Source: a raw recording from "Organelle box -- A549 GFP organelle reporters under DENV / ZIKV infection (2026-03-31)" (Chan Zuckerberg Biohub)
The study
Live A549 human lung adenocarcinoma cells, each well carrying one GFP-tagged organelle marker (SEC61B, TOMM20, EEA1, PEX3, CLTA or RAB11A), were imaged in 3D every 6 h on a spinning-disk confocal. Conditions were Dengue virus, Zika virus and two uninfected replicate wells.

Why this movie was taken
It is one field of uninfected control well B5, one of 18 uninfected CLTA fields (wells A5, B5), for comparison with 9 Dengue (C5) and 9 Zika (D5) fields. It was not chosen for what it shows and may be uneventful. Left: GFP-CLTA, a marker for clathrin-coated vesicles, as a maximum projection that may not span the whole cell depth. Right: label-free phase of the same field, one plane. Scale 0.352 µm per pixel. Only 4 frames, at 0, 6, 12 and 18 h after the first, so cells can move, divide or detach unseen between frames. Display uses gamma 0.7 with fixed contrast; the brightest parts can saturate. Bleaching, drift and focus are uncorrected. The archive's predicted nucleus and membrane channels are not shown. Fields of one well may overlap and are not independent replicates.

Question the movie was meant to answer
Without virus, how do the distribution and brightness of GFP-CLTA, and the number, shape and arrangement of the cells, compare across the four time points?

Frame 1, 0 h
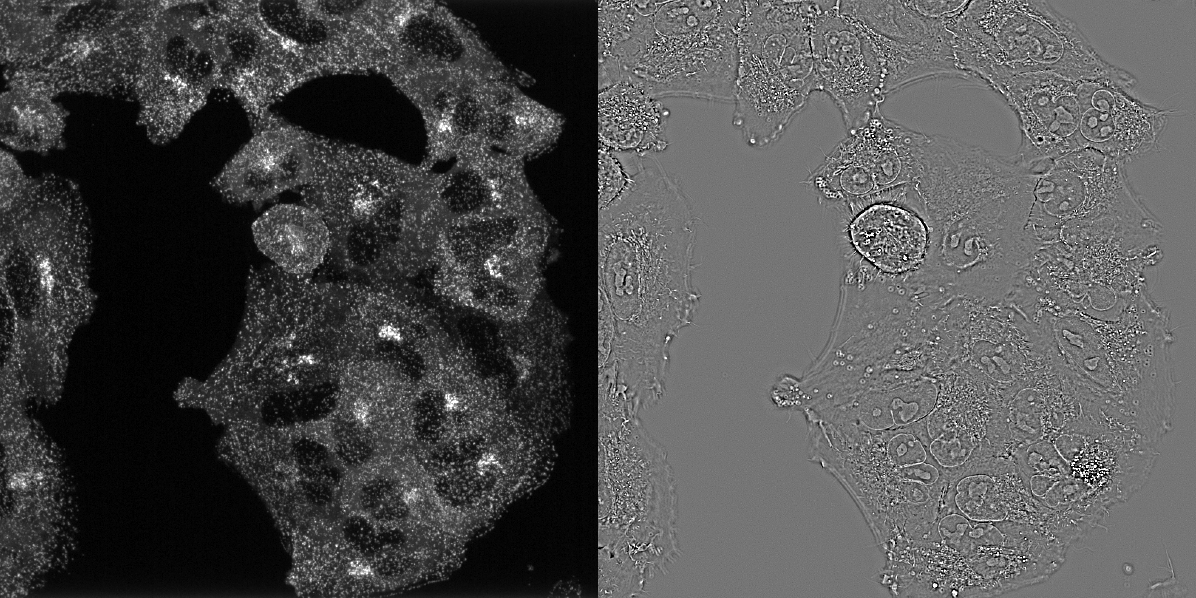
These A549 lung epithelial cells are running steady clathrin-mediated traffic, with no virus present. Clathrin light chain A, tagged here with GFP, binds the heavy chains that assemble into cages. At the plasma membrane these coats bend pits inward to take up receptors and ligands, and at the trans-Golgi network and endosomes they sort cargo. Dengue and Zika can enter through this route, so this well shows how far the clathrin pattern shifts through growth and movement alone.

The spread cells carry both pools: scattered puncta out to their edges, probably coated pits and vesicles, and a dense cluster beside many nuclei, probably trans-Golgi and endosomal clathrin. Nuclei exclude most of the marker, and phase shows intact nuclei with nucleoli. The cells form cohesive sheets but are not confluent; free edges with broad lamellae and small protrusions border open substrate, leaving room to migrate and divide.

One cell at the edge of the gap has rounded up. It lacks a clear nuclear shadow, and its clathrin is spread through the cell with a brighter central patch. Mitosis is likely, since clathrin is known to bind spindles, but no chromosomes are labelled and a detaching cell could also look round; later frames may help decide.

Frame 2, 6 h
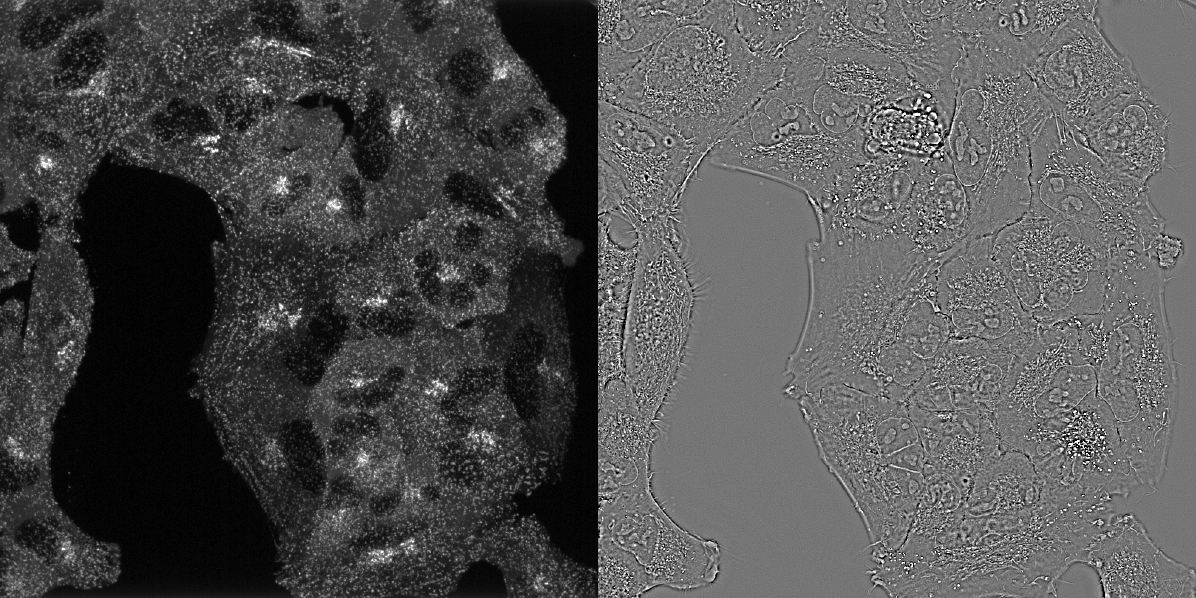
The cells are spreading and migrating into open substrate, and clathrin traffic keeps its two-pool layout while they do so. Cells now cover about 76% of the field, up from 65%. The enclosed upper gap has shrunk to a thin crescent, and the upper sheet now meets the left-hand cells, leaving one smooth, concave free edge. Actin tension probably shapes that edge: phase shows straight fibres in the broad lamella, where some clathrin puncta line up in rows, perhaps because stress fibres limit where coats form. Short spikes along the left-hand cell's margin are probably retraction fibres or filopodia. GFP-CLTA is about 10% dimmer per cell area, which bleaching or thinner cells could explain.

The rounded cell is gone from its earlier place. Two granular cells adjoin near it, but one holds two nuclei around a single clathrin cluster and matches the binucleate cell that already stood beside the rounded cell, so they are probably not its two daughters. Another rough, refractile cell sits beside the crescent, with diffuse GFP-CLTA and few puncta. It could be mitotic, dying or the same rounded cell displaced, so division remains unproven.

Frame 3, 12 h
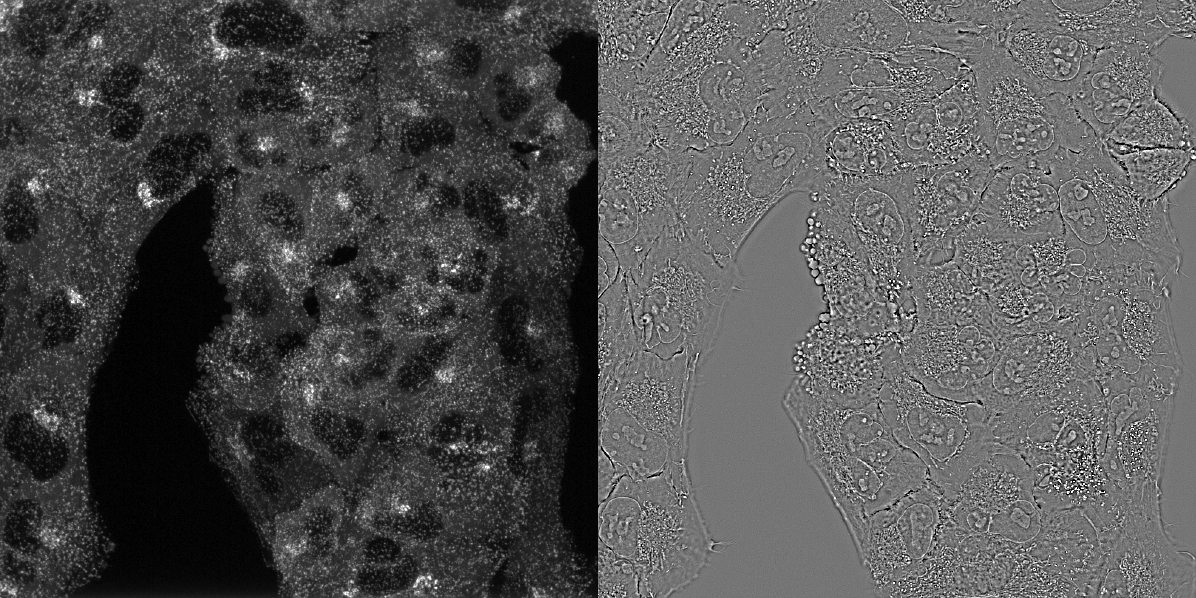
The sheet is closing its gaps by spreading and crowding, and cells now cover about 85% of the field. The left-hand cells have advanced roughly 10 µm into the opening, the upper crescent and lower notch have filled, and nuclei look more closely packed, though migration into the field could add to any division.

The opposite free edge has changed behaviour: where a broad, fibre-rich lamella lay, smaller cells now bear rows of round blebs. The blebs carry dim, even GFP-CLTA with few puncta, as expected if membrane lifts off the actin cortex and cytosol containing unassembled clathrin flows in. Two adjoining blebbing cells each keep a nuclear shadow and a clathrin cluster. They may be daughters respreading after mitosis, when cells can bleb, but stress or early apoptosis could look similar. Small gaps behind them suggest that they contracted away from neighbours. At the outer margin on the far side of the sheet, two compact wedge-shaped cells meet along a sharp dark cleft; these too could be a recent daughter pair or contracting cells.

The refractile cell is no longer recognisable; its fate went unseen. Elsewhere, puncta and juxtanuclear clusters persist in place but are slightly dimmer again, so the clathrin layout tolerates this rearrangement.

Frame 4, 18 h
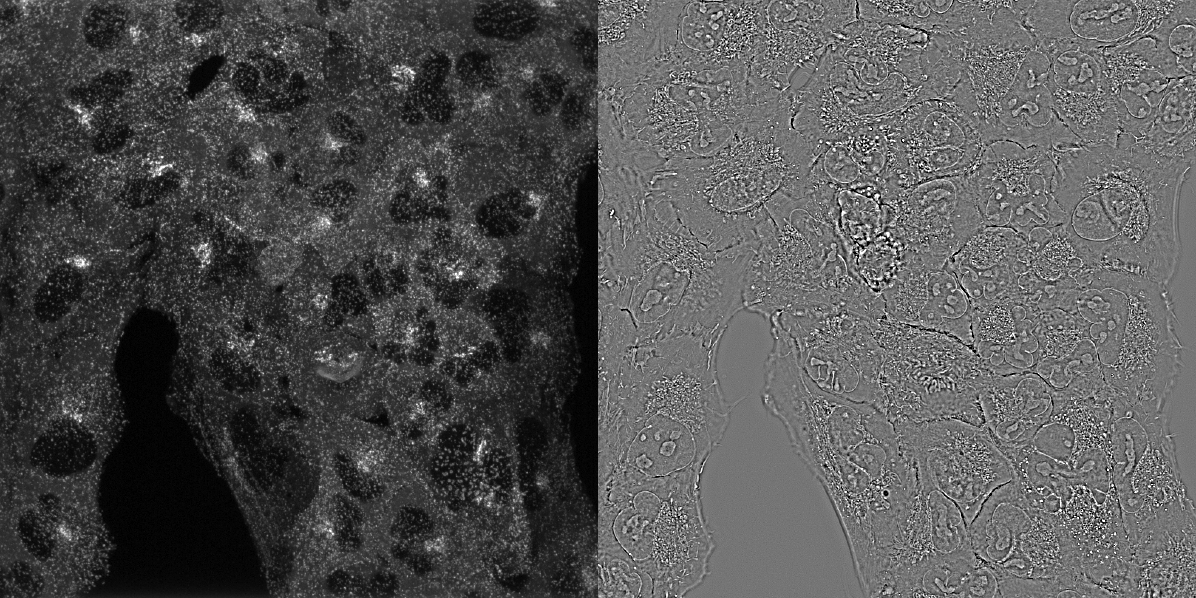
The two cell sheets are joining and closing the opening like a zipper. Its upper end has sealed over nearly 50 µm, leaving narrow dark clefts along the seam. Lamellae advancing from both sides probably met and began forming junctions. The upper right notch and the small gaps behind the blebbing cells have also filled; one new slit has opened in the upper sheet, but cells cover about 91% of the field.

The blebbing margin is now smooth and spread. This fits transient blebbing, but neighbours may have replaced those cells: two small, rough, refractile bodies now sit just behind the old margin. One coincides with a rounded patch of diffuse GFP-CLTA with few bright puncta. They could be dying cells being extruded, or a rounded post-mitotic pair.

Deeper in the sheet, one flat cell is probably in mitosis. It shows no nuclear outline or shadow; instead short rods, probably chromosomes, fan out along a smooth crescent of GFP-CLTA. Clathrin is known to bind and stabilise spindle kinetochore fibres [PMC3702553], so the crescent is probably spindle clathrin, though mitochondria around a membrane fold could look similar.

Puncta and juxtanuclear clusters persist in most cells, so their layout is stable, but GFP-CLTA has dimmed by about a fifth over 18 h. Uninfected fields elsewhere dim alike, so this is not particular to these cells; bleaching or focus may contribute.

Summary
These uninfected A549 cells run clathrin traffic through two pools: scattered puncta, probably coated pits and vesicles, and juxtanuclear clusters, probably trans-Golgi and endosomal clathrin. Both pools persist, growing gradually dimmer, while the epithelium rearranges.

At 0 h cohesive sheets border open substrate, and one rounded cell sits at a gap edge. By 6 h the cells have spread, the upper gap is a crescent, and a fibre-rich lamella faces the main opening. The rounded cell is gone from its place; its fate was not seen, and one of the two granular cells nearby is a binucleate cell that was probably already there. By 12 h the crescent has filled, smaller cells with round blebs occupy that margin, and a compact pair sits at the far margin. By 18 h the opposing sheets have met along the upper opening, the remaining margin is smooth, two refractile bodies lie behind the old edge, and one cell deeper in the sheet is probably in mitosis.

Spreading, migration and probably proliferation drive closure; the six-hour intervals cannot separate their contributions.

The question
Partly answered. All four frames show GFP-CLTA in puncta and juxtanuclear clusters, largely excluded from nuclei. Brightness falls step by step: over 18 h the mean signal within cells drops by about a fifth and the contrast of the brightest puncta by about a quarter. Three other uninfected fields, from this well and another, fall similarly (mean 19 to 24%). Bleaching, focus, cell thickness and the projection could explain this, so no change in clathrin level is established, but a virus comparison must allow for it.

Cell arrangement changes clearly: cells cover about 65, 76, 85 and 91% of the field at the four times, as the sheets merge at 6 h, crowd at 12 h and approach confluence at 18 h. More nuclei occupy the field by the end, very roughly 30 rising to 50 nuclear shadows, but lobed and multiple nuclei make this a poor cell count, and migration may contribute. Shape shifts from broad lamellae to more closely packed cells, with blebbing at 12 h. One field cannot represent the well or show viral effects.

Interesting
1. Marginal cells bleb at 12 h, and the margin is smooth at 18 h. This could be post-mitotic respreading, or stressed cells being replaced. Blebbing is clear; its cause is uncertain. Imaging every few minutes with histone, membrane and caspase reporters would distinguish these.

2. One region of the lower sheet holds a dense cluster of refractile granules at 0, 6 and 12 h, apparently looser by 18 h. A549 cells can form lamellar bodies [PMC5085087], but lysosomes, lipid droplets or engulfed debris are equally possible. Persistence through 12 h is fairly clear, though the cell was not tracked. LysoTracker, lipid dyes and electron microscopy could identify the granules.

3. One cell at 18 h carries a smooth crescent of GFP-CLTA bordered by a fan of short rods, with no nuclear outline. This is probably spindle clathrin beside mitotic chromosomes, in a cell that has stayed flat; mitochondria around a membrane fold is the main alternative. Confidence is moderate. Histone and tubulin labels would settle it. The linear GFP-CLTA streaks in some cells at 6 h remain unexplained: stretched Golgi or coats aligned with actin are possible, and TGN46, AP-2 and actin labels would test this.

